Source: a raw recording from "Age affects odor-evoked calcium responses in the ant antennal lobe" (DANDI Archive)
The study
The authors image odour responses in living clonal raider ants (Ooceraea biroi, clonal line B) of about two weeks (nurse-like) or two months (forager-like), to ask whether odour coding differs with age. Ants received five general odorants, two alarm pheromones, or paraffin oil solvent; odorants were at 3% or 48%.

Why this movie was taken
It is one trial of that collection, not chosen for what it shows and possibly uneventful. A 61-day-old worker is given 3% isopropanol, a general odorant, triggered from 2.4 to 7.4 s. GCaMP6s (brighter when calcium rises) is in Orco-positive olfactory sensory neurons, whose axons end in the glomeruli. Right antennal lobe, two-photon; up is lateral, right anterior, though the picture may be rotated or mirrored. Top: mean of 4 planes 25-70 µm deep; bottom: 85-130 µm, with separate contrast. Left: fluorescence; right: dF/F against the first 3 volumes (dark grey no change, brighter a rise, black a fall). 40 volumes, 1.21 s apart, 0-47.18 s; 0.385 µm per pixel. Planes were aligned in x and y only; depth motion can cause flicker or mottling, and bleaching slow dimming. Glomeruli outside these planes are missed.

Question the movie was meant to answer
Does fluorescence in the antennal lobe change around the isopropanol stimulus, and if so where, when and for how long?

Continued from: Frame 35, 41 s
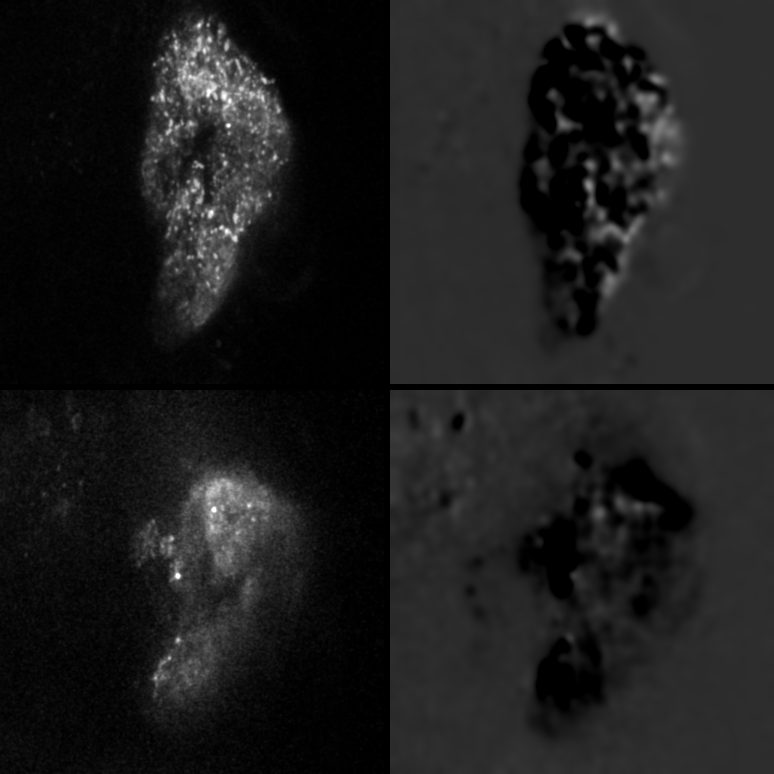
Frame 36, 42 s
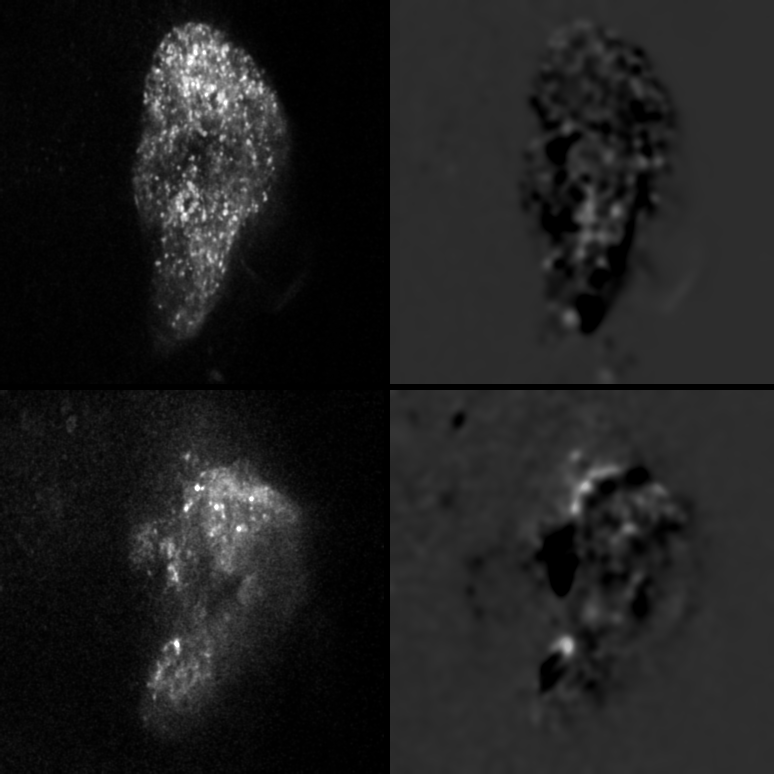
The sensory terminals still show no odour response nearly 35 s after isopropanol ended; the lobe now completes most of its return in one volume, after sliding and only starting to recover at 40-41 s. The superficial outline rounds out again, streaked puncta become crisp, and dense internal losses thin to mottling. The anteromedial rim flips from rise to loss, as at 31 s. Such a fast release fits a muscle relaxing, though no muscle is visible.

Deeper, the medial punctum and the posterolateral chain return together, the chain now under a bright arc that probably marks a shifted neuropil edge. The large anterolateral loss shrinks to a small patch, so it was mainly displacement. Superficial and deep planes recover largely together here, so the deep-first sequence is not a fixed rule.

The posterior cluster and superficial medial tip stay low. The tip's loss has a small rise beside it, favouring residual displacement; at the cluster, bleaching or reduced resting calcium could still contribute.

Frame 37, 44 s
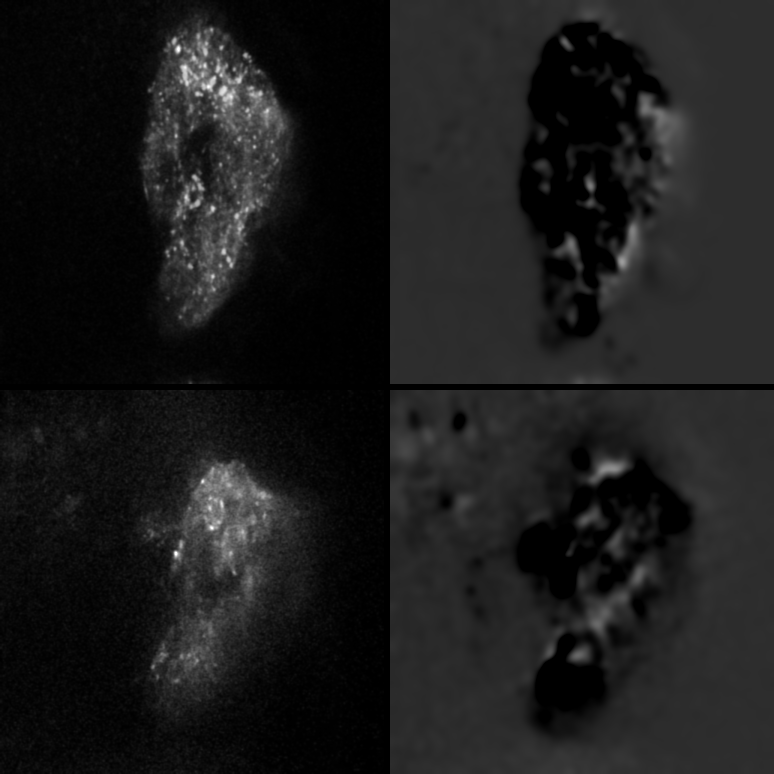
The sensory terminals still show no odour response about 36 s after isopropanol ended; within one volume the lobe is thrown into a third large excursion, the most extensive so far. In the superficial planes, dense losses fill the lateral and posterior neuropil, the central hollow reopens, and the anterior and anteromedial margins switch from loss to a bright rim. Widespread inhibition could lower terminal calcium, but it would not reshape the outline or brighten one flank, and bleaching is not this abrupt.

Deeper, the medial punctum and posterolateral chain vanish, the posterior cluster nearly disappears and the medial mass darkens. A ring of puncta appears in the lateral mass, perhaps terminals bordering a glomerulus newly in focus. The band of rise running toward the medial mass resembles those at 11 and 39 s, so it again fits displacement better than calcium entry.

The return at 42 s was therefore only a pause. Excursions now come closer together, perhaps because the ant is struggling, though no muscle is visible.

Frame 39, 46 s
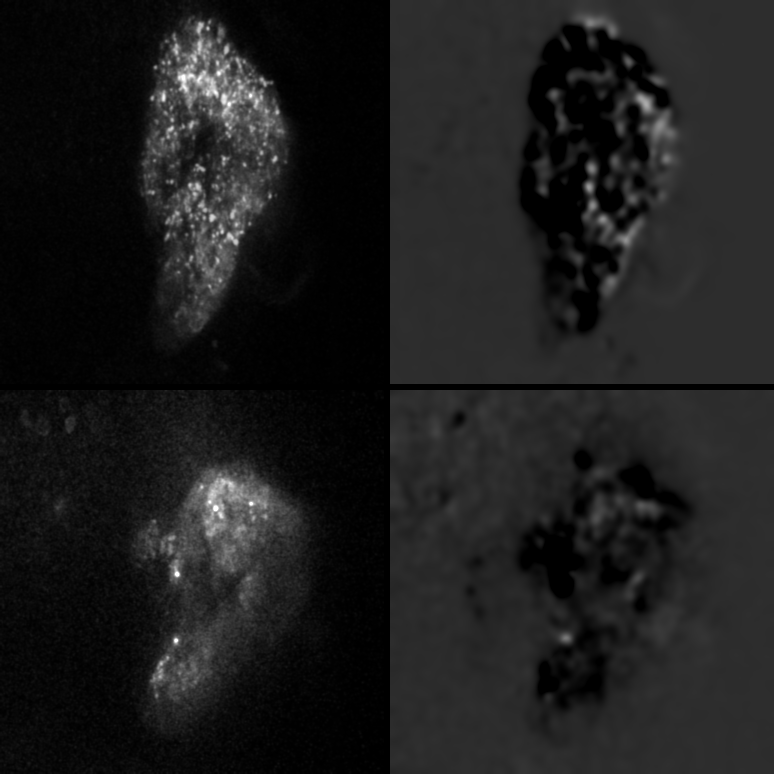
The sensory terminals still show no odour response nearly 39 s after isopropanol ended; the lobe stays strongly displaced at 45 s and is returning by 46 s. The deep band of rise toward the medial mass fades within one volume while most surrounding losses remain. That is faster than GCaMP6s would usually clear a strong calcium load, so the tissue probably passed through an intermediate position.

By 46 s the medial punctum is back, the posterior cluster regains puncta, and the medial loss shrinks. In the superficial planes, dense losses only break up and puncta look doubled or streaked, as at 41 s, so the lobe was probably moving between the averaged planes.

With the recording almost over, no glomerulus has shown a sustained rise tied to isopropanol. A weak response hidden by movement, or one outside these planes, remains possible. Repeated excursions through similar patterns long after the odour suggest body or muscle movement, though its source is not visible.

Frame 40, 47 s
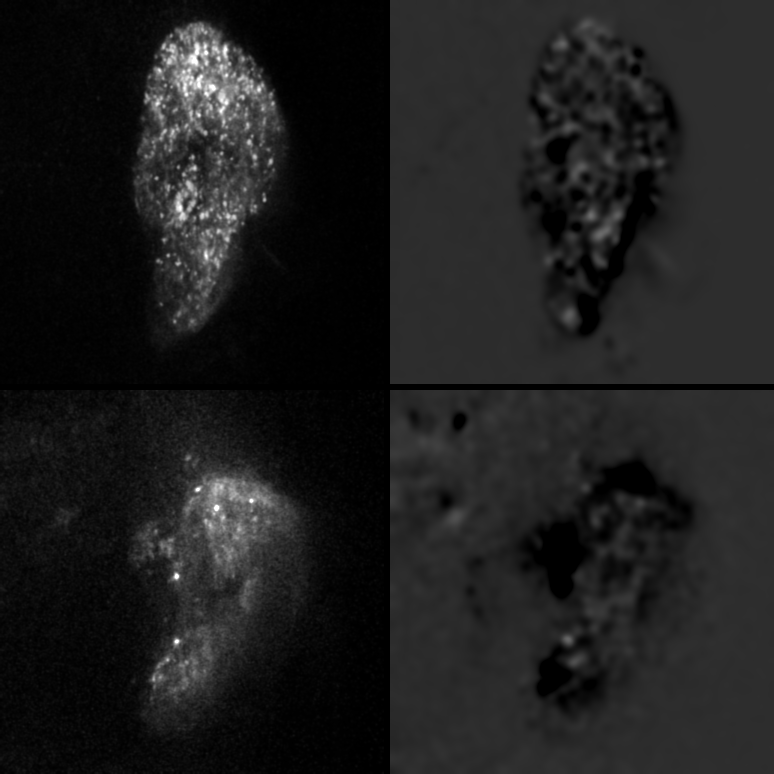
The sensory terminals end the recording without a recognisable calcium rise to isopropanol, nearly 40 s after the odour ended; the lobe completes most of its return from the third excursion in one volume. The superficial outline rounds out, doubled puncta become crisp, the posterior ring reappears, and dense losses thin to mottling. The anteromedial margin flips from rise to loss, as at 42 s, so the neuropil boundary is probably sliding back, perhaps as a muscle relaxes.

Much of the superficial interior is again near baseline, which argues against heavy bleaching or lobe-wide suppression. The compact posterolateral patch is the exception: it is still about 45% below its level at 0 s, as it has been since about 15 s whenever the lobe was near its resting position. Its terminals probably hold less calcium than at the start. Deeper, the medial punctum holds and a posterolateral punctum returns, but losses at the posterior cluster and lateral edge grow denser. That is too abrupt for bleaching, so residual displacement contributes.

Across the trial, the large fluorescence changes follow movement rather than odour timing. This does not show that the neurons ignored isopropanol: a weak response could be hidden by movement, or lie outside these planes.

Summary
Odorant receptors paired with Orco depolarise sensory neurons in the antenna; spikes then bring calcium into their terminals in antennal lobe glomeruli, driving transmitter release. Here GCaMP6s reports that terminal calcium. The terminals begin with resting signal at 0 s and show no recognisable rise during isopropanol (2.4-7.4 s) or afterwards. One compact superficial patch near the posterolateral edge, about 9 µm across, dims instead: about 25% below its 0 s level at 6 s, nearly 40% at 11 s and about 45% by 15-16 s, then it stays low to the end. Otherwise the lobe mainly moves. It shifts briefly at 1 s, before the odour. A deep central rise at 11 s comes with a displacement that recurs at 22 s and, more strongly, at 29, 39 and 44 s. Deep puncta appear and vanish together (lost at 22 s, back at 23 s). Three large excursions, at 28-29, 39-41 and 44-46 s, redraw the superficial outline and produce dense apparent losses. Each largely reverses within a volume or two, so widespread silencing of the neurons is unlikely. By 47 s the superficial lobe is mostly restored, apart from that patch, and the deep posterior cluster remains dim.

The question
Fluorescence does change, but I find no change attributable to isopropanol. No glomerulus shows a rise that begins with the odour, persists and then decays. When the same ant was given 3-hexanone, the deep lateral mass rose about 55-70% during the pulse and took some 20 s to fade; the matching places here stay near or below baseline during the pulse, so a response of that size is unlikely there. The early faint candidates track focus and are lost whenever the lobe shifts. The posterolateral fall is the best candidate for a real calcium change, because it starts at about the trigger and survives every shift in depth. It is not specific to isopropanol: a similarly placed and timed fall appears with 3-hexanone in this ant and with solvent alone in another, and it is absent from this ant's other isopropanol trial. The largest changes come more than 20 s after offset (29, 39-41, 44-46 s) with altered outlines, so they are movement. The movie answers only partly: movement could hide a weak response, glomeruli outside these planes were missed, and one trial cannot show that isopropanol is undetected.

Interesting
1. A patch the size of a small glomerulus, bright at rest, loses about 40-45% of its signal and does not recover within 47 s, against roughly 12% for typical superficial neuropil in comparable positions. Its terminals may fire less once the air stream or solvent arrives, or resting activity may subside after imaging starts; the fall is clear, its cause a guess. It was already about 14% down at 2.4 s, so the odour need not be the trigger. Recordings with no stimulus, air alone and a longer baseline, with a calcium-insensitive reference label, would separate these.

2. The lobe makes three similar excursions with shortening intervals, and a fainter shift at 1 s. This ant's other isopropanol trial has comparable excursions at different times, so they are not locked to the odour. Muscle contraction or struggling could drive them; I am confident of movement, but not its source. Filming the mouthparts, antennae and body during imaging would test this.

3. The deep posterior cluster dims from about 7 s and is low at 22, 31 and 47 s, although most of the superficial interior recovers. Displacement certainly contributes during excursions; bleaching or lowered resting calcium is possible, with low confidence. A reference label and full depth stacks before and after could separate these.

4. Terminals form a bright ring around a darker core in the superficial posterior neuropil (0, 22, 31, 47 s), and a ring of puncta appears deeper at 44 s. Sensory axons may occupy the rim of some glomeruli, leaving the core to other neurons. The superficial ring is clear, but this reading is a guess. Synaptic and projection neuron labelling or electron microscopy would test it.

